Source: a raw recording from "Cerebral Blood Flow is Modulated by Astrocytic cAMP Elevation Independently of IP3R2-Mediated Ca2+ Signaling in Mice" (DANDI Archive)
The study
Astrocytes wrap the brain's blood vessels. The authors ask whether a rise in astrocyte cAMP changes vessel diameter in mice, and whether that needs calcium release through the IP3 receptor type 2. Blue light drives a cAMP-making enzyme (bPAC) in astrocytes; control mice, receptor knockouts, startle and whisker stimulation are comparisons.

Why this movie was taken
It is one of several startle-session recordings, not chosen for what it shows, and may be uneventful. Awake male mouse, 17 weeks, Mlc1-driven Pink Flamindo in astrocytes (brighter when cAMP rises). One-photon macroscope view of the cortex from above, spanning both hemispheres; vessels are dark, single cells unresolved. Left: fluorescence, fixed contrast. Right: smoothed change from the first 16 s, black -7.5%, mid-grey none, white +7.5%. Blood volume, movement and bleaching also alter brightness, including along the large venous sinuses. Excerpt of 150 frames, 0 to 119.2 s, 0.8 s apart, each averaging 4 raw frames (601-1200 of 7440). Small sideways shifts corrected, bleaching not. Startle times are not stored; one probably falls near 24 s. Scale not recorded; view may be rotated or mirrored.

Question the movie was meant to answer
Does brightness change during the startle session, and if so when, where, in which direction, and with what likely cause?

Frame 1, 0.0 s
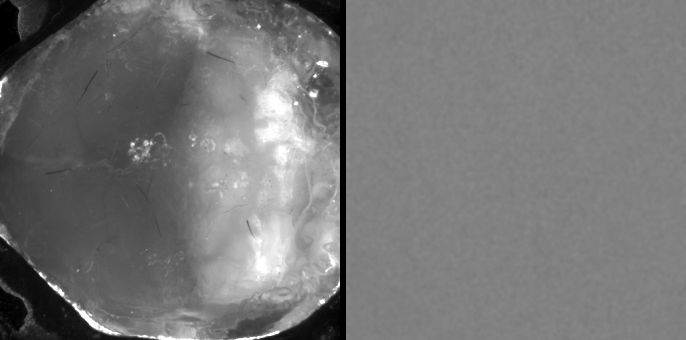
The astrocytes of the dorsal cortex are at baseline. Across both hemispheres the change map is nearly uniform, with only fine-grained noise and no patch of raised or lowered Pink Flamindo signal. This frame belongs to the 16 s reference period, so flatness is partly built in; it shows steadiness, not how much cAMP the cells hold.

Astrocytes tile the cortex and press their endfeet against arterioles, capillaries and veins. Noradrenaline acts on their alpha-1 receptors through Gq and IP3 to release calcium, largely via IP3R2, and on beta receptors through Gs to raise cAMP. The two need different amounts of drive: in auditory cortex an abrupt air puff raised astrocyte calcium strongly but cAMP not detectably, while sustained noradrenaline release raised cAMP slowly, peaking after about 30 s (PMC6981284). A single startle may therefore raise bulk cAMP little or not at all; if it does, the brightening should be slow, widespread and bilateral. Vessel dilation would instead add blood that absorbs light, dimming the tissue, while veins that lose blood would brighten.

Resting fluorescence is very uneven, with one end of the window much brighter than the other. This probably reflects sensor expression, overlying tissue and illumination more than regional cAMP, so the informative measure is each region's change from its own baseline.

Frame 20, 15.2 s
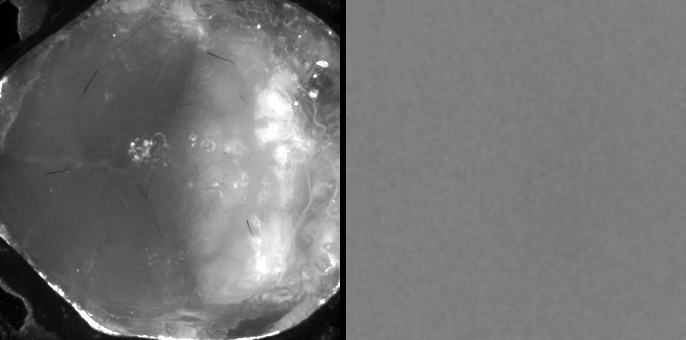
The astrocytes stay at rest through the reference period, with no sign of a cAMP rise. The Pink Flamindo signal only sinks very slightly and almost evenly across both hemispheres, from a trace above the reference average to a trace below it, a drift of well under 1%. Such a slow, featureless decline is most simply explained by sensor bleaching, which is uncorrected here. A small global fall in cAMP or rise in blood volume cannot be excluded.

No darker lines emerge along the midline sinus or the large surface vessels, so there is no visible sign of a sizeable vascular change. In awake mice, spontaneous movement and arousal can drive noradrenaline release and dilation, so this quiet stretch suggests the animal was fairly settled, though behaviour is not shown. A later cAMP rise would have to overcome this slight downward drift, while a faster or vessel-patterned dimming would need more than bleaching to explain it.

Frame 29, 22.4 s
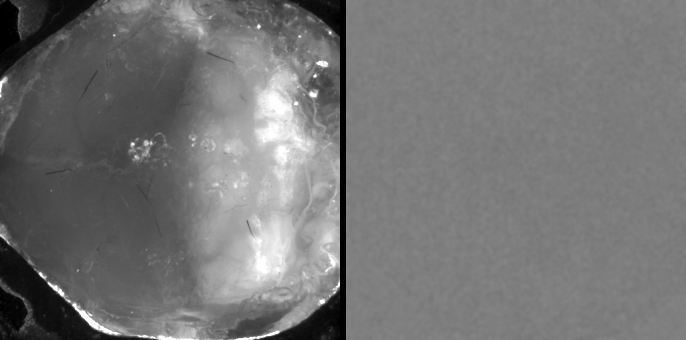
The astrocytes remain at rest up to the probable time of the startle, with no visible rise in cAMP. From 16 s on, the frames no longer contribute to their own reference, so the flatness now means more than it did earlier. Pink Flamindo stays within about half a percent of baseline across both hemispheres.

The tissue does dim slightly and slowly, most at the brighter end, reaching about -0.5% near 17 s and recovering to about -0.2% by 22.4 s; the rest of the cortex follows at about -0.2% and returns to -0.1%. Lasting several seconds and then reversing, this is not bleaching. A small spontaneous swing in blood volume is the likeliest cause, as vessels in an awake mouse dilate and constrict slowly at rest.

Neither the midline sinus nor the surface branches stand out in the change map. Any noradrenaline release so far has probably been too small to shift bulk astrocyte cAMP detectably, though changes confined to single cells or endfeet would be missed. This is a stable level, give or take half a percent, for judging what follows.

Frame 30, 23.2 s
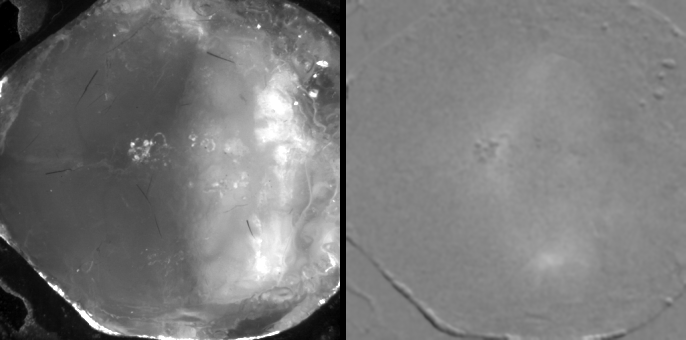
The mouse has probably just flinched, and the large veins at the back of the brain seem to lose blood at once. Abrupt paired light-dark edges at the window rim show a very small shift of the head. Four other startle recordings of this series jolt at this same moment, so a startle stimulus is the likely trigger.

Pink Flamindo brightens by up to 2% along a V-shaped arc spanning both hemispheres, with its point near the midline spots, and by about 3% in a patch at the lateral end of one arm. That course is the one expected of the transverse sinuses, so less absorbing blood in them is the best explanation. In other work, locomotion makes draining and meningeal veins lose blood early (PMC11931294), and most dural vessels constrict (PMC4181491). Tilt or defocus could add to it, but the tiny sideways shift that explains the rim edges does not account for the patch.

Appearing within one 0.8 s step, the change is too early for a bulk cAMP rise, which would have to build and persist after the edges fade.

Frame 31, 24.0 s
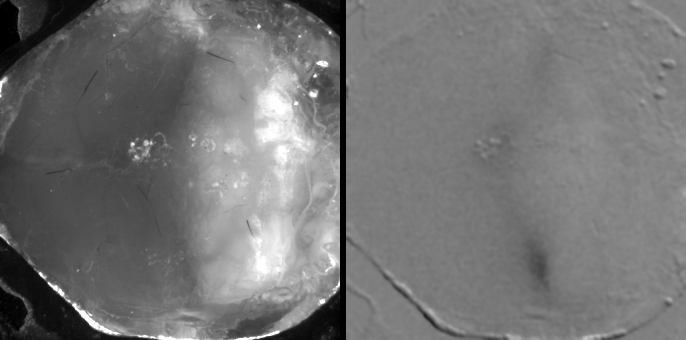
The large veins have probably swung the other way, filling with blood within 0.8 s, while astrocyte cAMP shows no sustained rise. Along the same V-shaped course that had just brightened, the tissue now darkens, most strongly, by roughly 3%, in an elongated patch at the lateral end of one arm.

A rapid pressure change during the flinch could push blood out of the sinuses and let it rush back. The rim edges are stronger than before, so the head is still shifting, but that small sideways movement explains little of the dark patch; tilt or defocus remains possible. The fixed bright spots look brighter only relative to their darker surround, because surface deposits are less affected by blood in the tissue beneath, so they are not evidence of refocusing.

The brightening has gone from the arc, which rules out bulk cAMP there: cAMP would not be expected to rise and then fall below baseline this fast. Beyond the arms, toward the brighter end, the tissue keeps about half a percent of its brightening. Slower noradrenaline-driven cAMP would still have time to appear.

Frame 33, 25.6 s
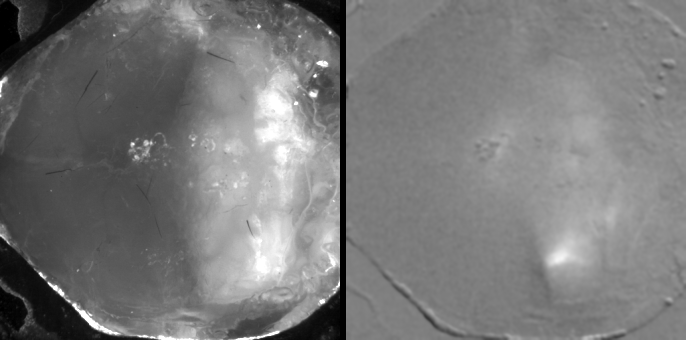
The veins at the lateral end of one arm of the V are probably emptying again as the flinch continues, and a cAMP rise in astrocytes is not yet established. Pink Flamindo brightens beside the dark patch by 24.8 s, and by 25.6 s this fan-shaped area reaches about 6 to 7% above baseline while the dark strip shrinks to its margin. A large sinus joined by a side vein could lose blood in this sharply bordered way. Tilt could contribute, but the slight sideways shift seen at the rim is too small to produce it.

A weaker brightening of about 2% also spreads over the brighter end of the window in both hemispheres. This bilateral part is where an early noradrenaline-driven cAMP signal could begin, but most of it has appeared within about 2.4 s of the jolt. That is faster than the tens of seconds reported for sustained noradrenaline drive (PMC6981284), so a loss of blood from the tissue explains its start better. Persistence of the broad component after the flinch would keep cAMP open for the later part.

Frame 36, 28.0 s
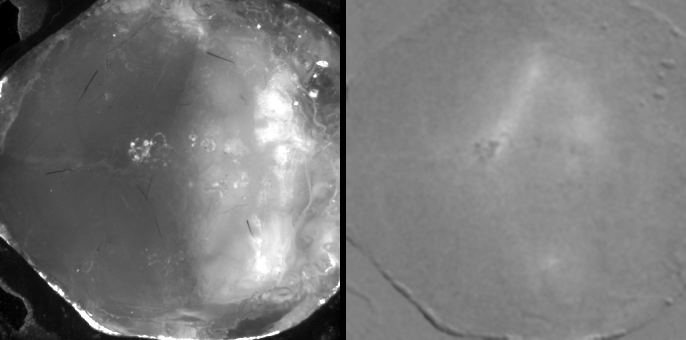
The cortex loses its focal lateral brightening within about 2.4 s, from 6 to 7% down to about 2%, and the paired dark margin is gone. That decay is too fast for bulk astrocyte cAMP and supports a vascular origin tied to the flinch, with tilt possibly adding.

In the opposite hemisphere, a narrow oblique band brightens instead. It is faint at 26.4 to 27.2 s and reaches about 3% by 28.0 s, running from near the midline spots out toward the lateral edge, along the arm of the V that flickered during the flinch. Astrocytes tile the cortex, so widespread noradrenaline would not be expected to raise cAMP along one straight strip. A transverse sinus holding less blood, and so absorbing less light, is the likeliest cause.

The weak brightening toward the brighter end persists at about 1 to 2%, clearest in the hemisphere with the band. It remains the best place to look for cAMP, but it rose with the flinch and has changed little since 25.6 s, so lower blood volume or defocus could also sustain it.

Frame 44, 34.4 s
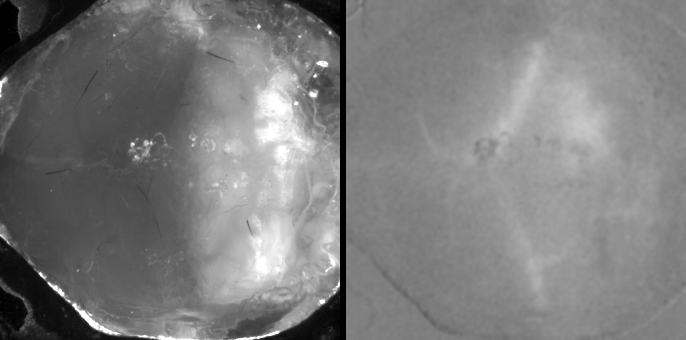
The large veins are now probably carrying less blood, or absorbing less light, on both sides of the brain. The oblique band has gained a partner in the opposite hemisphere, faint at 28.8 s and clear by 30.4 s, and the pair diverges from the midline near the fixed bright spots. A thin curved tributary also brightens beside that junction, with a fainter counterpart across the midline. This layout resembles the transverse sinuses and draining veins, which would put the brighter end posterior. The bands outlast the rim edges, which weaken by about 31 s, so displacement is unlikely as their cause. Four other startle recordings of this series show the same Y at about this delay, so it looks like a stereotyped venous response to the startle.

Separately, a broad patch beyond the first band climbs to roughly 3 to 4% by 34.4 s, while both bands soften slightly. About half of that rise was already present by 25.6 s, and only the slower remainder has a pace that suits noradrenaline-driven astrocyte cAMP. It is much stronger on one side, so local blood volume or residual defocus remains possible. The rest of the cortex shows no comparable rise, which argues against a strong, uniform cAMP response so far.

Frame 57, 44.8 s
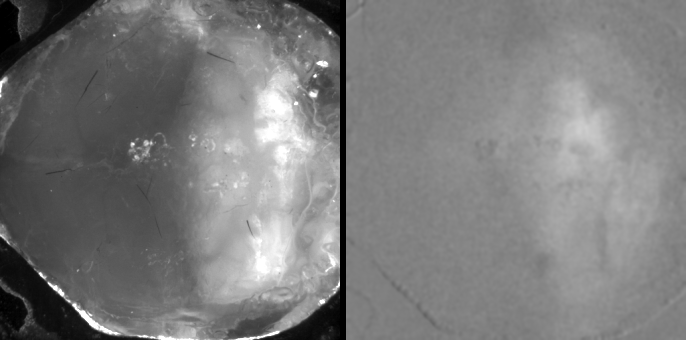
The large veins have probably refilled with blood, while a slower brightening of the tissue has levelled off. The weaker oblique band is nearly gone by 40 s, and the stronger one and its curved tributary by about 43 s. Pink Flamindo in the broad patch peaked near 38 s at about 4.5% and then held at about 4%, and a fainter rise of roughly 2% extends across the midline into the opposite hemisphere. Low blood in the sinuses therefore cannot alone explain the patch.

The rest of the cortex is not quite flat: it rose to about 0.3% above the reference by 37 to 39 s, some 0.4% above its pre-startle level, and has slipped back to about 0.15%. A broad, bilateral component peaking about 15 s after the startle could include noradrenaline-driven cAMP, but a single startle did not raise astrocyte cAMP detectably in auditory cortex (PMC6981284), and a widespread fall in blood volume would look the same.

Stronger sensor expression at the posterior end, with background diluting the response elsewhere, could explain its uneven size. A dark line persists in the second hemisphere, so vessels still shape the signal. The fixed bright spots look dim only relative to brighter surroundings and say nothing about focus.

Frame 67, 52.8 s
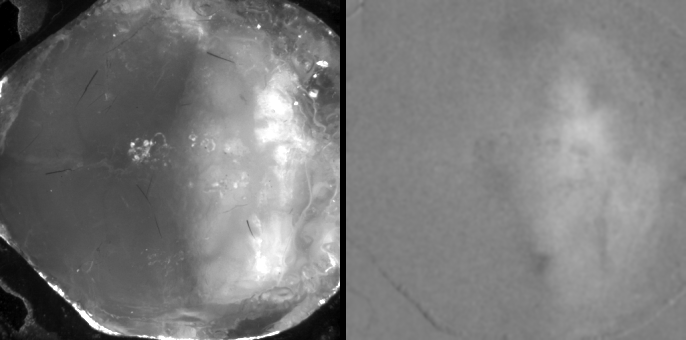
The slow tissue brightening is holding at a plateau, as expected if astrocyte cAMP stays raised for tens of seconds. Pink Flamindo stays at roughly 4% in the strongest patch, which no longer climbs, while the opposite hemisphere holds at about 2%. Nearly 30 s after the startle, this persistence argues against a brief flinch as the sole cause, but a lasting change in focus or capillary blood volume could still contribute. Four other startle recordings of this series hold a similar posterior plateau of roughly 1 to 2.5% at this time, so it is probably part of the response to the startle, whatever its mix of cAMP and blood.

A separate, faster process acts at the lateral end of the weaker sinus band. A small spot there darkens around 46 to 49 s, almost clears by 50.4 s, then returns at 52.8 s with a faint oblique shadow along the band toward the midline. Such reversals over seconds, along a vein that emptied earlier, suit swings in venous blood volume far better than bulk cAMP. The rest of the cortex remains within about 0.2% of baseline, so a strong cortex-wide response is still not shown.

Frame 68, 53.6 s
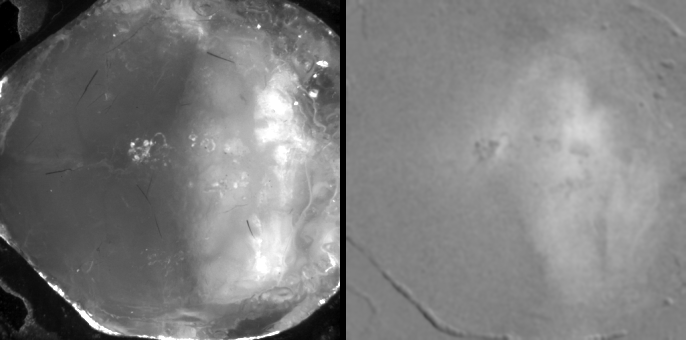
The mouse has probably moved again, about 30 s after the startle, on top of the slow plateau. Within one 0.8 s step, paired light-dark edges return at the rim, much as at 23.2 s. Four other startle recordings of this series show no jolt at this moment, although all jolt at 23.2 s, so a spontaneous movement is likelier than a second startle.

Pink Flamindo also brightens by perhaps 1% in an arc reaching from the plateau toward the midline spots, mainly in the hemisphere with the strongest patch. The arc lies along the stronger sinus band, so the veins are probably beginning to lose blood again; the change is too abrupt to count as new bulk astrocyte cAMP. The small dark spot at the lateral end of the weaker band largely clears just as fast, which fits the same venous emptying. Slight tilt or defocus could add to both.

The older plateau remains visible underneath, so raised cAMP there is still possible but now harder to measure.

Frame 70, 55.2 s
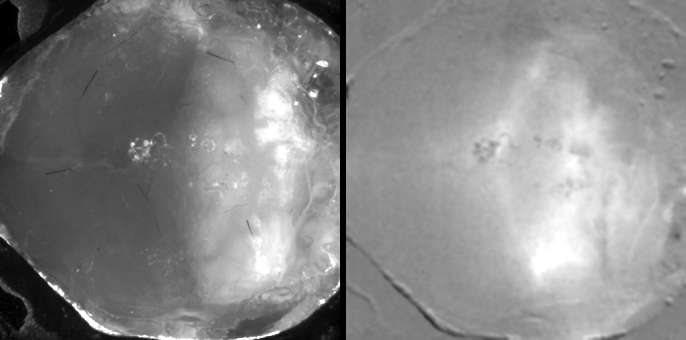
The mouse's brain is probably repeating the fast venous sequence of the startle, rather than starting a new cAMP response. Little changes at 54.4 s. Within the next 0.8 s, a sharply bordered patch at the lateral end of the weaker sinus, in the hemisphere opposite the strongest plateau, jumps beyond the map's 7.5% ceiling, to about 9%. It lies where the fan-shaped brightening of 25.6 s stood, and is far too fast for bulk astrocyte cAMP.

The rim edges strengthen in the same step, so movement accompanies it. The sideways shift is tiny and explains almost none of the brightening, leaving a sudden loss of absorbing blood as the likeliest cause, with tilt or defocus possibly adding. The oblique band on the plateau side strengthens, with a fainter partner across the midline, as if the sinuses empty whenever the animal moves, perhaps through a pressure change.

Pink Flamindo also rises more broadly around the plateau, and by roughly 0.5 to 1% across the rest of the cortex. Any cAMP contribution cannot be separated until these fast changes fade.

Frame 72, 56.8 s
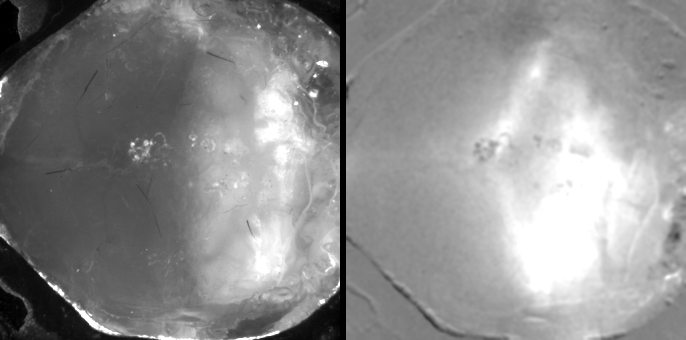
The tissue at the posterior end is responding far more strongly than after the startle, most likely through a fast loss of absorbing blood that accompanies the movement. Within 1.6 s, the lateral patch spreads toward and across the midline, saturating the map at +7.5%; fluorescence itself is up by about 14% at the lateral end of the sinus. Pink Flamindo brightening this fast and large would be unusual for bulk astrocyte cAMP, although a smaller cAMP rise could be hidden beneath it.

The rim edges have not grown while the brightening has, so simple displacement does not explain it. Both oblique bands strengthen, and fine vessel-like lines sharpen beyond the patch, supporting a vascular cause; tilt or defocus could still add to it. A cluster of light-dark spots has also appeared at the posterior rim since 55.2 s, suggesting that tissue or fluid has shifted there.

If the bands are transverse sinuses, the tissue beyond them may be midbrain or cerebellum, which is a guess. The rest of the cortex joins in weakly, at about 1 to 1.7% above baseline, so the blood loss is brain-wide but strongest behind the sinuses.

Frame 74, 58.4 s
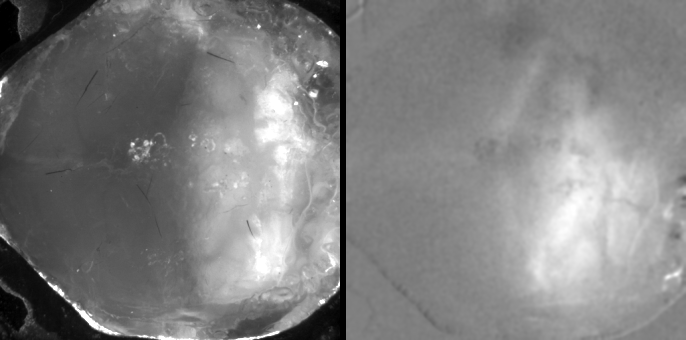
The veins and tissue are probably refilling with blood as the mouse settles. The response barely changes to 57.6 s, then collapses within the next 0.8 s. The central region drops out of saturation to roughly 4 to 6%, both oblique bands fade (one almost completely), the weak brightening of the rest of the cortex vanishes, and the rim edges weaken sharply.

That speed rules out bulk astrocyte cAMP as the main source of the lost signal. The rim edges fade in the same step, so the blood loss ends when the movement ends. A pressure change accompanying movement could briefly empty the veins and so link the two.

A residual Pink Flamindo brightening remains, strongest in the hemisphere where the lateral patch began rather than on the side of the earlier plateau. Fine vessel branches now stand out darker than the tissue around them, in both hemispheres, so small vessels may be filling or dilating. A cAMP component could underlie this residue, but it must outlast the next several seconds to be credible.

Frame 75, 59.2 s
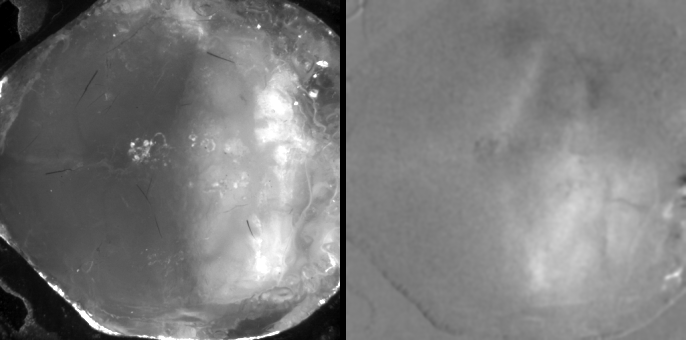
The tissue is still losing its fast brightening, probably as blood returns and small vessels dilate, so most of the residue from 58.4 s is not astrocyte cAMP. Within 0.8 s, Pink Flamindo in the hemisphere where the lateral patch began drops again, from roughly 4 to 6% to about 2 to 4%, and the part reaching across the midline largely fades.

The opposite hemisphere now sits near baseline, at about 1%, where the earlier plateau had been, and its lateral part is 0.5 to 1% below baseline. A branching vessel darkens there, as expected if surface vessels dilate and carry more blood. Bulk cAMP would not be expected to vanish within seconds, so this weakens the cAMP reading of that plateau, unless the dilation is masking it.

A fine vessel branch in the first hemisphere also stays darker than its surroundings, while one oblique band persists weakly, so the sinuses may still hold less blood than at rest. The remaining broad brightening could still include cAMP, but it has not stabilised.

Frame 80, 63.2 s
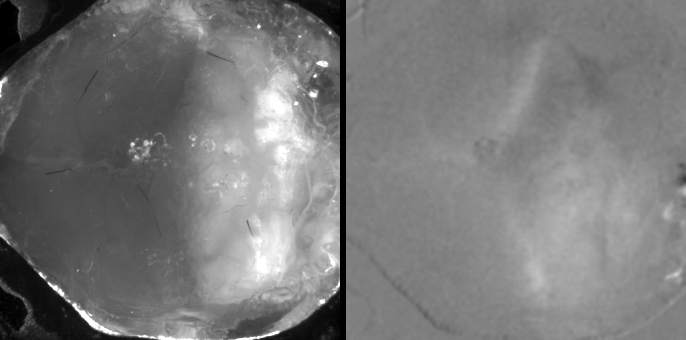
The cortex has moved from the fast movement phase into a slower vascular one, much as it did after the startle. The strong oblique band brightens again by about 60.8 s and then holds, its partner across the midline re-emerges, and a faint line appears along the midline sinus. This is a second venous phase, so I was wrong at 59.2 s to treat the band as merely incomplete recovery. The sinuses may be holding less blood, or, as a guess, carrying better-oxygenated blood that absorbs less light after a rise in flow.

Fine surface branches are dark at the same time. Those in the earlier-plateau hemisphere are darkest around 60 to 61.6 s and have faded only by about half at 63.2 s; a short segment near the midline appears around 61.6 s and is nearly gone by 63.2 s. Bright sinuses beside dark small vessels fit surface vessels dilating while dural veins give up blood, a pairing reported during locomotion (PMC4181491).

The Pink Flamindo residue falls to roughly 2% in one hemisphere and under 1% in the other, and its decline is slowing. A small cAMP component could now be emerging beneath it, but it still needs to hold or grow.

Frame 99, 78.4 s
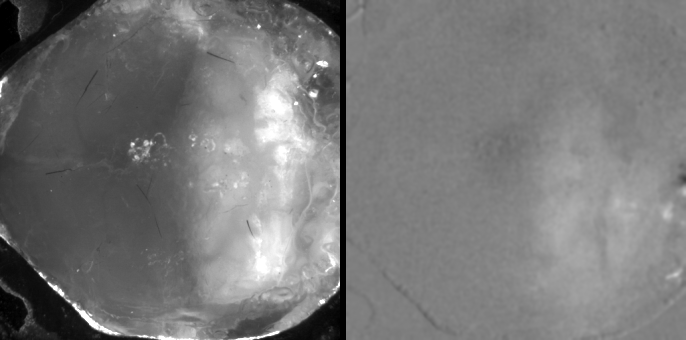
The large veins probably return to their resting blood content, while a slower tissue brightening persists at the posterior end, now the better candidate for raised astrocyte cAMP. The oblique bands and midline sinus fade steadily and are gone by about 73 s, closing the second venous phase as the first one closed.

Beneath them, Pink Flamindo holds at roughly 1.5 to 2% and extends across the midline. In the earlier-plateau hemisphere it climbs back from about 0.7% to 1.2% by 67 s, as the dark surface branches there clear, then sits near 1%. That recovery suggests returning small-vessel tone was part of what set its level. Having outlasted the fast changes by over 10 s, the brightening meets the persistence test, which suits noradrenaline-driven cAMP without proving it. Its front edge follows the steep resting-fluorescence boundary, so regional sensor expression, a different tissue beneath, or lasting defocus could also set its limits. A fine dark vessel line remains within it.

Tissue around the midline spots, where the sinuses meet, sinks slightly below baseline, perhaps as they fill. The remaining cortex shows no rise.

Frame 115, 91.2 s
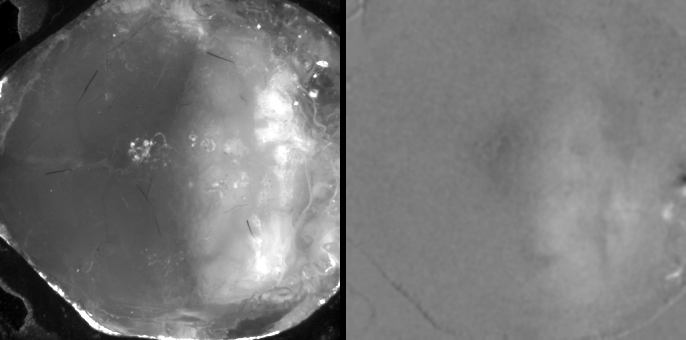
The astrocytes at the posterior end keep their slow brightening, so a sustained cAMP rise remains possible. Pink Flamindo stays at roughly 1 to 2% on both sides of the midline, now more than 30 s after the movement at 53.6 s, with no clear growth or decay. The brain is essentially still throughout: the rim edges flicker only minimally. Continuing movement therefore cannot be sustaining the plateau, though lasting defocus or altered blood volume could.

Just outside the plateau, tissue near the midline spots, where the sinuses meet, darkens slowly to almost 1% below baseline, and a small lateral notch at the far end of the weaker sinus deepens by 88.8 s. Both sites brightened when the veins emptied, so their slow dimming suits venous blood volume creeping up better than uniform bleaching or a fall in cAMP. The remaining cortex still shows no rise, so a cortex-wide cAMP response is not supported.

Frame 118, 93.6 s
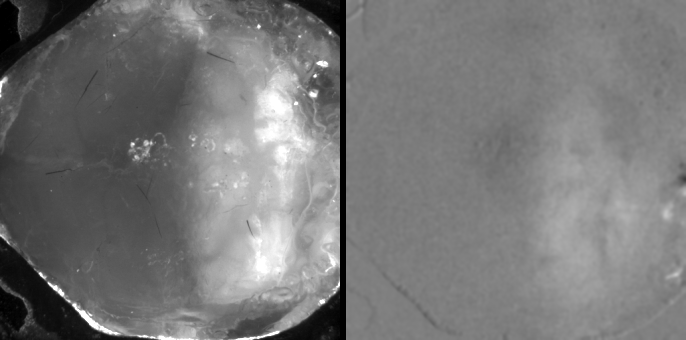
The large veins probably empty briefly and refill, while the astrocytes at the posterior end keep their plateau. Within 0.8 s of the last note, the dark area around the midline spots largely fades and the lateral notch nearly clears. The extra brightness traces both sinus arms, meeting at the midline spots, and by 93.6 s most of it has gone, with the area near the spots partly dark again. A small movement or a pressure change is a plausible trigger, although the rim edges hardly change.

Pink Flamindo in the plateau brightens by about 0.5% on both sides in the same steps, peaking at 92.8 s, and the rest of the cortex by 0.1 to 0.2%. By 93.6 s most of that has reversed too. A rise and fall within about 2 s that follows the veins is blood, not new cAMP. The slow dimming at the sinuses seems to continue beneath it. The sustained plateau remains compatible with cAMP, still without spreading across the remaining cortex.

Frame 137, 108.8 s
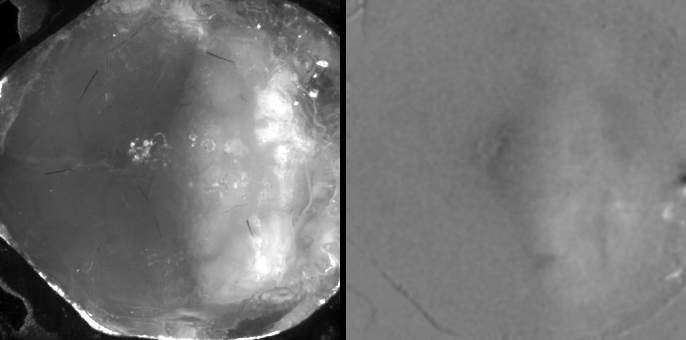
The large veins probably take up more blood than at rest, and the posterior brightening drops with them. Pink Flamindo there stays almost flat to about 101 s, then loses roughly 0.4% between 102 and 105 s on both sides of the midline and stays at about 0.5 to 1.3%. The rest of the cortex falls by 0.1 to 0.2% at the same time.

Over the same few seconds, dark lines appear along both oblique sinus arms, the reverse of the bright bands seen earlier. The lateral notch at the end of one arm is back by about 98 to 101 s and deepens to below baseline by 105 s, while tissue where the arms meet reaches about 1 to 1.5% below baseline by 106 to 108.8 s. A drop in a few seconds that is shared by sinuses and tissue fits returning blood volume better than cAMP being broken down by phosphodiesterases, which should fade more gradually and spare the veins. Waning cAMP could still contribute to the slower part, as could bleaching. The remaining cortex shows no rise.

